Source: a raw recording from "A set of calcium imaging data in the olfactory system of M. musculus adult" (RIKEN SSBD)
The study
In vivo two-photon GCaMP imaging of the adult mouse olfactory system (sensory neuron cell bodies, their axon terminals in glomeruli, mitral/tufted dendrites and cell bodies), comparing activity during nasal airflow and during odors at several dilutions.

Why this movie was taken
It is one full-field odor recording of many, with guaiacol 1:1000 (dilution inferred from the file name). The mouse is living and tracheotomized, with artificial sniffing at one cycle per 0.6 s (inferred). GCaMP3 (brighter when calcium rises) is in mitral/tufted cells, probably dendrites in glomeruli (inferred). Both panels show the same 509 x 509 µm field, 1.99 µm per pixel. Left: fluorescence, fixed contrast, lightly smoothed. Right: dF/F against the mean of 48-53 s: black no change, red +30%, yellow +80%, white +150% or more, blue -25%, cyan -50%. 88 frames, 0.429 s apart, 39.9 to 77.3 s of an 81 s recording. Odor time is not recorded; onset near 55 s is inferred from signal timing in sampled trials of the series. Frames are a 3-frame running mean, without motion or bleaching correction; single sniffs are not resolved, and fast flicker or banding may be aliasing.

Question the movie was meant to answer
Does mitral/tufted calcium signal change around odor presentation, and if so where, when, in which direction and for how long?

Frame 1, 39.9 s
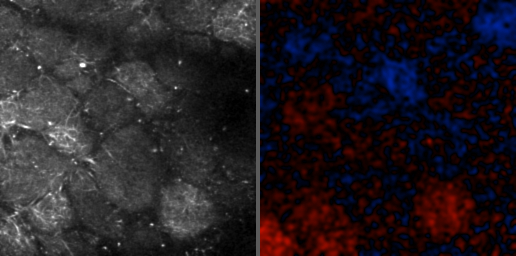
These are glomeruli of the olfactory bulb, the rounded neuropil units where sensory axons carrying the same odorant receptor converge onto the dendritic tufts of mitral and tufted cells. The GCaMP3 signal probably comes from those tufts: most glomeruli, roughly 70-120 µm across with the largest near 120 by 160 µm, are filled with fine, mottled processes, and brighter dendrite-like fibres run between them. In other work, glutamate from the sensory axons depolarizes the tufts and raises their calcium, while periglomerular and short-axon cells inhibit them. Nasal airflow alone can also drive many sensory neurons, so even a clean-air baseline is active (PMC13116878). Guaiacol should add input to the glomeruli whose receptors bind it, and lateral inhibition could lower calcium in others.

The bulb is now probably in clean air under artificial sniffing, about 15 s before the inferred odor onset. Calcium is not uniform: a few glomeruli in the lower field sit about 10-15% above their later 48-53 s reference level, while two in the upper field sit 8-10% below it. Because these differences fill whole glomeruli, unlike the fine speckle elsewhere, they suggest that the cells sharing a glomerulus fluctuate together. They are probably sniff-locked activity caught at different moments of one slow scan, and this first frame averages fewer scans, so the rhythm is less smoothed here. An odor response will have to exceed this background. Resting brightness alone does not rank activity, since expression and focal depth also vary.

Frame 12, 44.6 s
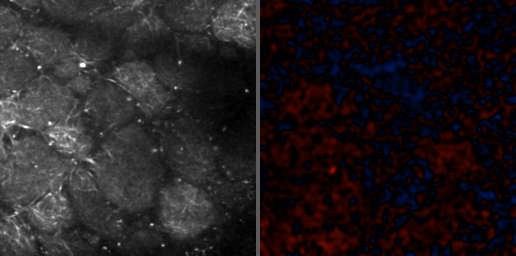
The tufts are still following the artificial sniff rhythm in what is probably clean air, with no odor-like response yet. The glomeruli that began low and the round one that began high cross their reference level within about a second, and the low ones swing slightly above it by 40.8 s, so those early differences were phases of a rhythm and not stable states. One large, rounded glomerulus, beside the compact one packed with bright fibres, behaves differently: its calcium stays about 4-11% above reference from 39.9 s through 44.6 s, wavering as it goes, and is fading at the end.

GCaMP3 signals usually decay within about a second, so the raised level probably reflects repeated excitation of its tufts, perhaps by airflow-driven sensory input or by bursting that its mitral and tufted cells share. Because it fills one glomerulus and largely spares the neighbours, whole-field movement or bleaching is an unlikely explanation. The wavering itself fits aliased sniffing: its crests at 40.8, 42.5 and 43.8 s lie about 1.5 s apart, the period at which a 0.6 s sniff should appear when scanned every 0.43 s. This glomerulus therefore has a variable baseline, and a small rise there later would be weak evidence for guaiacol.

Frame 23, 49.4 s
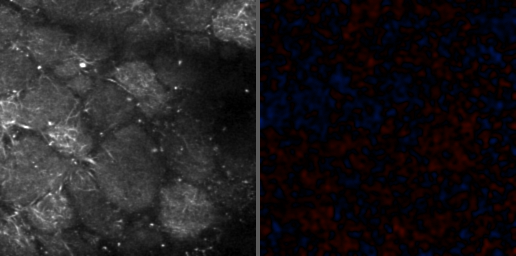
The glomeruli remain in their probable clean-air state, with weak calcium fluctuations and no sustained odor-like response. The large, rounded glomerulus beside the compact bright one, together with nearby glomeruli on that side, is slightly raised at 45.5 s, mostly low at 46.3 s, broadly raised again at 48.5 s and slightly low by 49.4 s. The bright round glomerulus on the opposite side does not follow: it is slightly below reference at 45.5, 46.8 and 48.5 s.

These reversals, only a few percent, recur about every 1.5 s, as expected for sniff-locked activity sampled too slowly, so the tufts probably receive airflow-driven input on each sniff. The glomeruli differ in strength: the rounded, compact, bright round and two upper glomeruli follow the rhythm clearly, while the largest one and those at the left edge barely do. The round glomerulus swings opposite to the upper ones mainly because it is scanned about half a sniff later, so its dips are no evidence of lateral inhibition. Resting fluorescence looks unchanged, and the small departures at 48.5 and 49.4 s lie within the reference period itself, so they indicate baseline variability that a guaiacol response must outlast and exceed.

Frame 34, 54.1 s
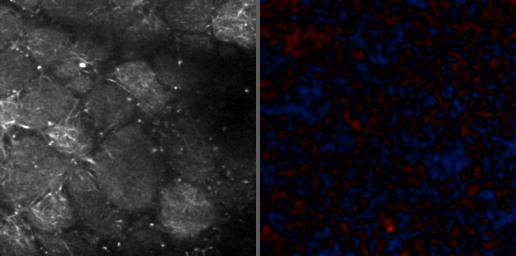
The mitral/tufted tufts are still in their baseline regime just before the inferred odor onset, with no glomerulus showing a strong, odor-like rise. Glomeruli around the compact bright one fall together at 51.1 and 52.4 s, rise weakly at 53.2 s and are mixed by 54.1 s. These shared reversals fit fluctuating airflow-driven input or aliased sniffing better than sustained excitation. A glomerulus farther up on that side rises slightly at 54.1 s, but this is no larger than earlier flicker.

Two changes last longer. The dim, sparsely labelled glomerulus between the largest one and the unlabelled region shifts from slightly raised at 49.4 s to below reference at 52.4-54.1 s. Reduced input or inhibition is possible, but so is a small focal shift, and the timing gives no case for guaiacol-evoked suppression. Just below the largest glomerulus, a cell-sized or smaller spot strengthens from 51.9 to 54.1 s, probably a local dendrite or small cell becoming active, or a process moving into focus.

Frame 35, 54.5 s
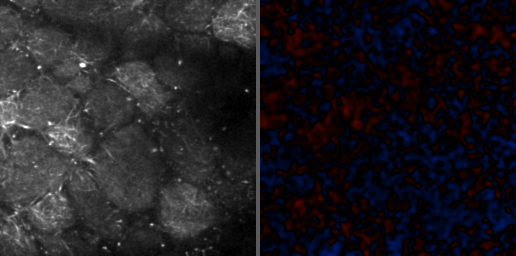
The tufts still show no clear guaiacol response, although calcium is weakly raised in part of the field just before the inferred odor onset. The compact, fibre-rich glomerulus, the dim glomerulus beside it and the bright fibres at the field edge shift from mixed or slightly low at 54.1 s to slightly raised at 54.5 s. The largest glomerulus does not join them and stays near or just below reference. This could be the first odor-driven input entering the running mean, but the same neighbourhood has reversed this way before at similar strength, so airflow-driven fluctuation or aliased sniffing explains it equally well. Only persistence and growth would favour guaiacol.

The small spot below the largest glomerulus has largely faded, so it was a brief local event or focal shift, not lasting activation. The sparsely labelled glomerulus is now less uniformly low, further weakening any case for sustained suppression there.

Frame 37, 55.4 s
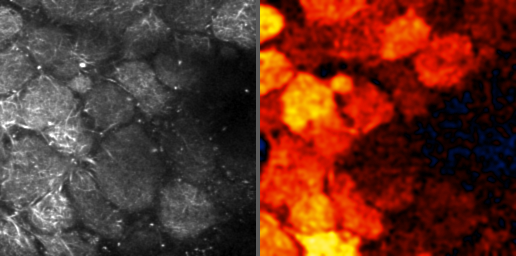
The mitral/tufted tufts now respond strongly and broadly, probably to guaiacol, whose receptors' sensory axons would be releasing glutamate onto them. Calcium rises about 30-50% in many glomeruli and 60-100% in a few, notably the one at the lower edge, another at the upper corner of the left edge and the rounded one above the compact fibre-rich glomerulus. These rises far exceed baseline flicker, fill whole glomeruli and show in raw fluorescence, revealing tufts that were dim before.

The response is selective: the largest glomerulus and the bright round one beside it have risen by less than 10%, perhaps because their receptors bind guaiacol poorly, because their drive arrives later or because inhibition limits them. Slight lows in the nearly unlabelled region are no evidence of suppression.

The lower half rises at 54.9 s and the upper half by 55.4 s, but this order comes mainly from line-by-line scanning: in two other guaiacol trials of this field the boundary falls much nearer the bottom. The running mean also pulls the rise about one frame early, so the tufts probably begin responding near 55.3 s and most of the responding field is recruited within about one 0.43 s scan.

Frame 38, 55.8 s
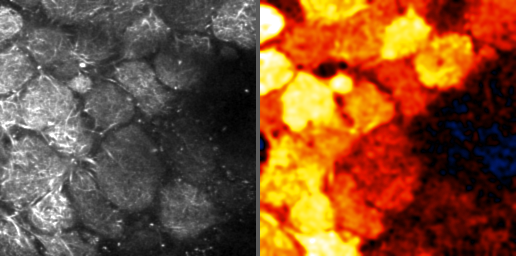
The guaiacol-associated excitation is still building across the mitral/tufted tufts. Most glomeruli that led at 55.4 s remain the strongest, now about 95-145%, and the upper-corner glomerulus of the left edge and the small round one beside the rounded responder approach 150%. The intermediate glomeruli climb too, so the response grows mainly by scaling up the same pattern. Continued sensory glutamate release over another sniff, tuft-to-tuft excitation and GCaMP3's slow rise could all contribute, and the running mean stretches the climb.

The largest glomerulus now rises throughout, from about 7% to about 24%. It is probably driven later or less strongly, though light from active neighbours above or below focus could add to it. The bright round glomerulus beside it has reached only about 10%, showing that strong selectivity persists. Narrow gaps between active glomeruli stay near baseline, which argues against a field-wide brightness artifact. No glomerulus shows clear suppression.

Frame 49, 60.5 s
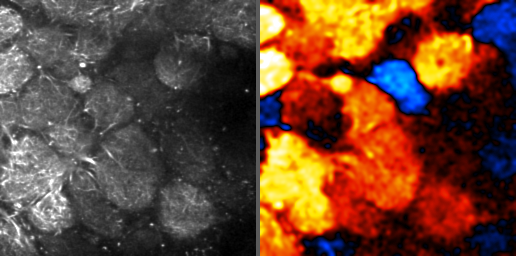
The guaiacol-associated response peaks broadly around 56.2-56.7 s, then splits into sustained, transient and excitation-then-suppression patterns. The left-edge glomeruli, the large fibre-rich one below them and the round one by the unlabelled region stay strongly raised, at about 70-130%, so their tufts probably still receive sensory drive. The rounded responder instead falls from about 135% to 20% by 60.5 s, and the compact fibre-rich glomerulus beneath it from about 65% to baseline, as could follow from adaptation or growing inhibition. A glomerulus above the oblique one also loses a 126% rise entirely.

The oblique glomerulus peaks near 45%, drops below baseline by 57.5 s and settles at about -38%, its tufts nearly vanishing in raw fluorescence. The bright glomerulus in the opposite upper corner and the lower-edge one, among the earliest and strongest to respond, reverse too. These staggered, glomerulus-shaped losses beside active neighbours argue against bleaching or movement, and the same glomeruli reverse or collapse in two other guaiacol trials. Loss of airflow-driven glutamate input, perhaps as overdriven sensory neurons adapt, or periglomerular and short-axon inhibition, probably silences ongoing activity; in other mice suppressed tufts nearly always showed reduced glutamate input (PMC8059884).

The largest glomerulus rises later than most, to about 65% at 56.7 s, and declines slowly. The bright round one beside it holds about 20-30%.

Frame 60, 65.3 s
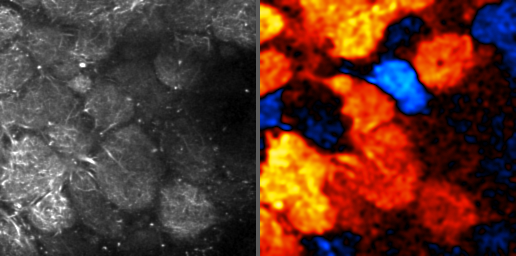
The sustained excitation is now running down slowly, at a rate that differs between glomeruli, while the suppression holds. The lower left-edge glomerulus loses most, from well over 100% to about 45%; its upper neighbour, the small round one and the one by the unlabelled region fall less. The large fibre-rich glomerulus is still near 70%, and the bright round one near the lower edge stays at roughly 20-30%.

This decline over about 5 s is much slower than GCaMP3 decay, so synaptic drive is probably weakening gradually, through sensory adaptation, presynaptic inhibition of the axons or slow odor clearance. Peripheral adaptation accounts for similar habituation in other work (PMC4585128). Uniform bleaching would not produce such unequal losses. The drive still pulses: the left-edge, small round and largest glomeruli, nearly free of sniff rhythm in clean air, now waver with its aliased 1.5 s period, so odor input probably arrives anew with each sniff.

The oblique glomerulus shows the reverse. It stays flat near -38%, and the sniff-linked flicker it had before odor is gone, so its tufts have probably lost their airflow-driven activity, whether at the sensory axon or through inhibition. The rounded responder returns to baseline, while the compact fibre-rich glomerulus beneath it goes slightly below, a weak undershoot. No abrupt, field-wide change marks odor offset.

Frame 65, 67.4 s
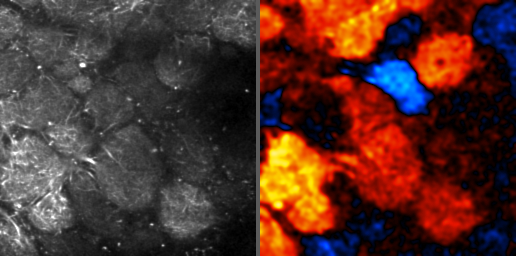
Excitation now drops quickly in a subset of glomeruli, after holding roughly steady or declining slowly until about 66.6-67.0 s. By 67.4 s the lower left-edge glomerulus is only about 15% above baseline and its upper neighbour is down from 61% to 42% within one frame, the glomerulus above the largest one has roughly halved to about 20%, and the small round one weakens too. The dim, fibre-crossed neuropil between the large fibre-rich glomerulus and the largest one starts first, falling from about 26% at 66.1 s to near baseline.

A loss this fast fits GCaMP3 decay after synaptic drive stops, so these tufts may be the first to lose guaiacol input as the odor ends. In two other guaiacol trials of this field the dim glomerulus and the one above the largest also begin to fall within about half a second of this time, so the drop is probably locked to the stimulus and not a chance fluctuation.

The large fibre-rich glomerulus, the round one by the unlabelled region and the bright round one barely change, which argues against a field-wide artifact. They may have higher-affinity receptors that still respond to residual odor, or longer-lasting tuft excitation. The oblique glomerulus stays suppressed, while the compact fibre-rich one lifts from its weak undershoot back to baseline.

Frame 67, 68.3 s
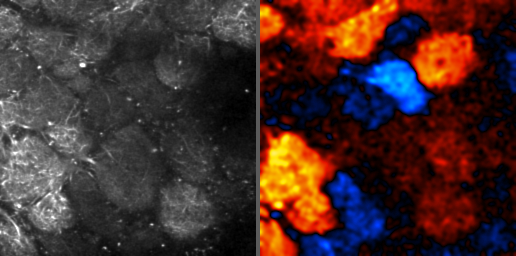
Excitation is now ending across the middle of the field, and the loss that began around 67.0-67.4 s persists. Sensory drive to these tufts has probably stopped, perhaps at odor offset. The largest glomerulus falls from about 27% to near baseline by 68.3 s, and the small round one fades entirely, from 32% to just below baseline.

Two neighbours overshoot downward: the dim glomerulus beside the large fibre-rich one is at about -10% by 67.8 s and -15% by 68.3 s, and the one above the largest goes from about +20% to about -7%. Decay of GCaMP3 alone would end at baseline, so inhibition outlasting excitation, or reduced airflow-driven input, is probably lowering their ongoing activity.

The large fibre-rich glomerulus stays strongly raised, and the round one by the unlabelled region even gains slightly, from about 43% to 48%. The sparsely labelled glomerulus beside the largest, almost silent during the odor, rises to about 14%, a small offset response that recurs in another guaiacol trial. The oblique glomerulus stays suppressed, but the upper-corner one returns from about -11% to baseline, so suppression may be lifting there.

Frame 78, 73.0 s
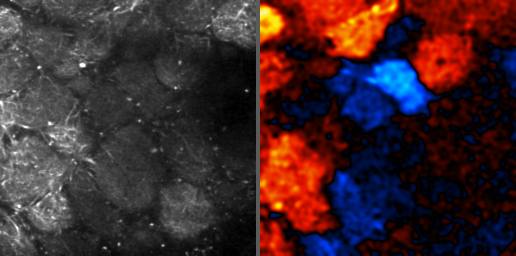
Excitation is still winding down slowly in the strong late responders, while several glomeruli in the middle of the field settle below baseline. From 68.3 to 73.0 s the large fibre-rich glomerulus falls from roughly 65% to 37%, and the round one by the unlabelled region from about 48% to 30%. A decline over seconds outlasts GCaMP3 decay, so residual odor or persistent tuft excitation probably still drives them.

The bright round glomerulus loses its modest rise by about 70.9 s. The small round one, among the strongest responders, drops to about -12% by 68.7 s and stays there, like the dim glomerulus and the one above the largest; the largest itself ends only 1-3% low. The oblique one stays near -40% and flat, so lasting inhibition or lost airflow-driven input remains likely.

Other glomeruli move upward: the lower left-edge one that dropped at 67.4 s regains about 25%, its upper neighbour strengthens from about 50% to 75%, and the bright upper-corner glomerulus becomes weakly raised and wavers with the aliased sniff rhythm again. Release from inhibition or recovery of sensory input is possible, and these opposite trends argue against bleaching alone. The left-edge drop was therefore not a final loss of drive.

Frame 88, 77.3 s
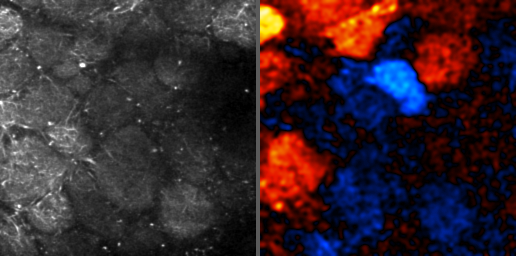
Excitation keeps winding down unevenly, and the response has not ended about 22 s after onset. The large fibre-rich glomerulus declines slowly, and the compact glomerulus directly below it falls from about 27% to 9%, mostly gradually. The upper left-edge glomerulus climbs further, from about 75% to 90%, so it is not simply being cleared of odor; persistent tuft excitation or release from inhibition may drive it, and slow baseline drift could add to such late offsets.

The oblique glomerulus remains near -37%, consistent with lasting inhibition or lost airflow-driven input. Suppression in the dim glomerulus beside the fibre-rich one eases slightly, suggesting partial recovery of ongoing activity.

Between 76.4 and 77.3 s, several glomeruli shift downward together: the bright round one dips to roughly -8%, the weakly raised upper-corner one loses its rise, and those above the fibre-rich glomerulus fall by about 10%. These are glomeruli that followed the sniff rhythm before odor, and this last frame averages fewer scans, so the rhythm is less smoothed. In two other guaiacol trials the bright round and upper-corner glomeruli shift upward in the same final frame. Sniff-locked activity is therefore likelier than new inhibition.

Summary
Olfactory sensory axons excite mitral/tufted tufts within glomeruli, and local interneurons can restrain them. From 39.9 to 54.5 s, probably in clean air, GCaMP3 showed only weak, reversing fluctuations. Many recurred about every 1.5 s, as a 0.6 s sniff should when scanned every 0.43 s, so some tufts probably followed airflow-driven input. At 54.9-55.4 s, probably as guaiacol arrived, calcium rose across much of the field within about one scan. By 55.8 s several glomeruli exceeded 80%, while the largest and the bright round one beside it rose far less.

After a broad peak at 56.2-56.7 s, the glomeruli diverged. The large fibre-rich one stayed raised, the rounded responder fell to about 20% by 60.5 s and to baseline by 65.3 s, and the oblique one fell below baseline by 57.5 s and remained near -40%. From about 67 s excitation dropped quickly in some glomeruli, and several then slipped below baseline. At 77.3 s the fibre-rich and upper left-edge glomeruli were still raised and the oblique one still suppressed. Adaptation, inhibition and changing airflow-driven input could all shape these differences.

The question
Yes for a change in calcium, and it is very probably tied to the stimulus. Against the 54.1 s baseline, 55.8 s shows strong, glomerulus-specific increases, with onset near 55.3 s. By 67.4 s some glomeruli remain raised, others are near baseline, and the oblique, bright upper-corner and lower-edge ones are below it. At 77.3 s excitation and suppression both persist, so total duration is not captured. Durations range from a few seconds to more than 22 s. Two other guaiacol trials of this field repeat the onset, the oblique suppression and the loss of excitation at 67-68 s, which fits an odor pulse of about 12 s. Odor timing is still inferred, and without a blank trial guaiacol's effect cannot be separated from an airflow change at the valve; small, late shifts could also be drift.

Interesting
1. The oblique glomerulus is briefly excited, then suppressed for about 20 s, its tufts fading in raw fluorescence and its sniff-linked flicker disappearing. This recurs in all three guaiacol trials. Loss of airflow-driven sensory input fits well, since suppressed tufts elsewhere nearly always show reduced glutamate input (PMC8059884), but inhibition is not excluded. Imaging sensory terminals as well, pausing airflow and locally blocking GABA receptors would help separate these.

2. Early strength does not predict duration: the rounded responder reaches about 135% but returns to baseline within 10 s, whereas the weaker glomerulus by the unlabelled region lasts to the end. The latter repeats closely in the other trials, but the rounded responder still holds about 87%, 42% and 20% at 60.5 s in trials 1, 2 and 3. If the files follow recording order, it may habituate across presentations. Randomized dilutions with paired terminal and tuft imaging would test it.

3. The upper left-edge glomerulus strengthens again, from roughly 42% at 67.4 s to about 90% at 77.3 s, while others decline. Release from inhibition or intrinsic bursting is possible; residual odor alone fits poorly. It also strengthens in trial 2 but not clearly in trial 1, so my confidence is moderate, and drift could contribute. Timed odor offsets, blanks, longer recordings and faster imaging would test it.

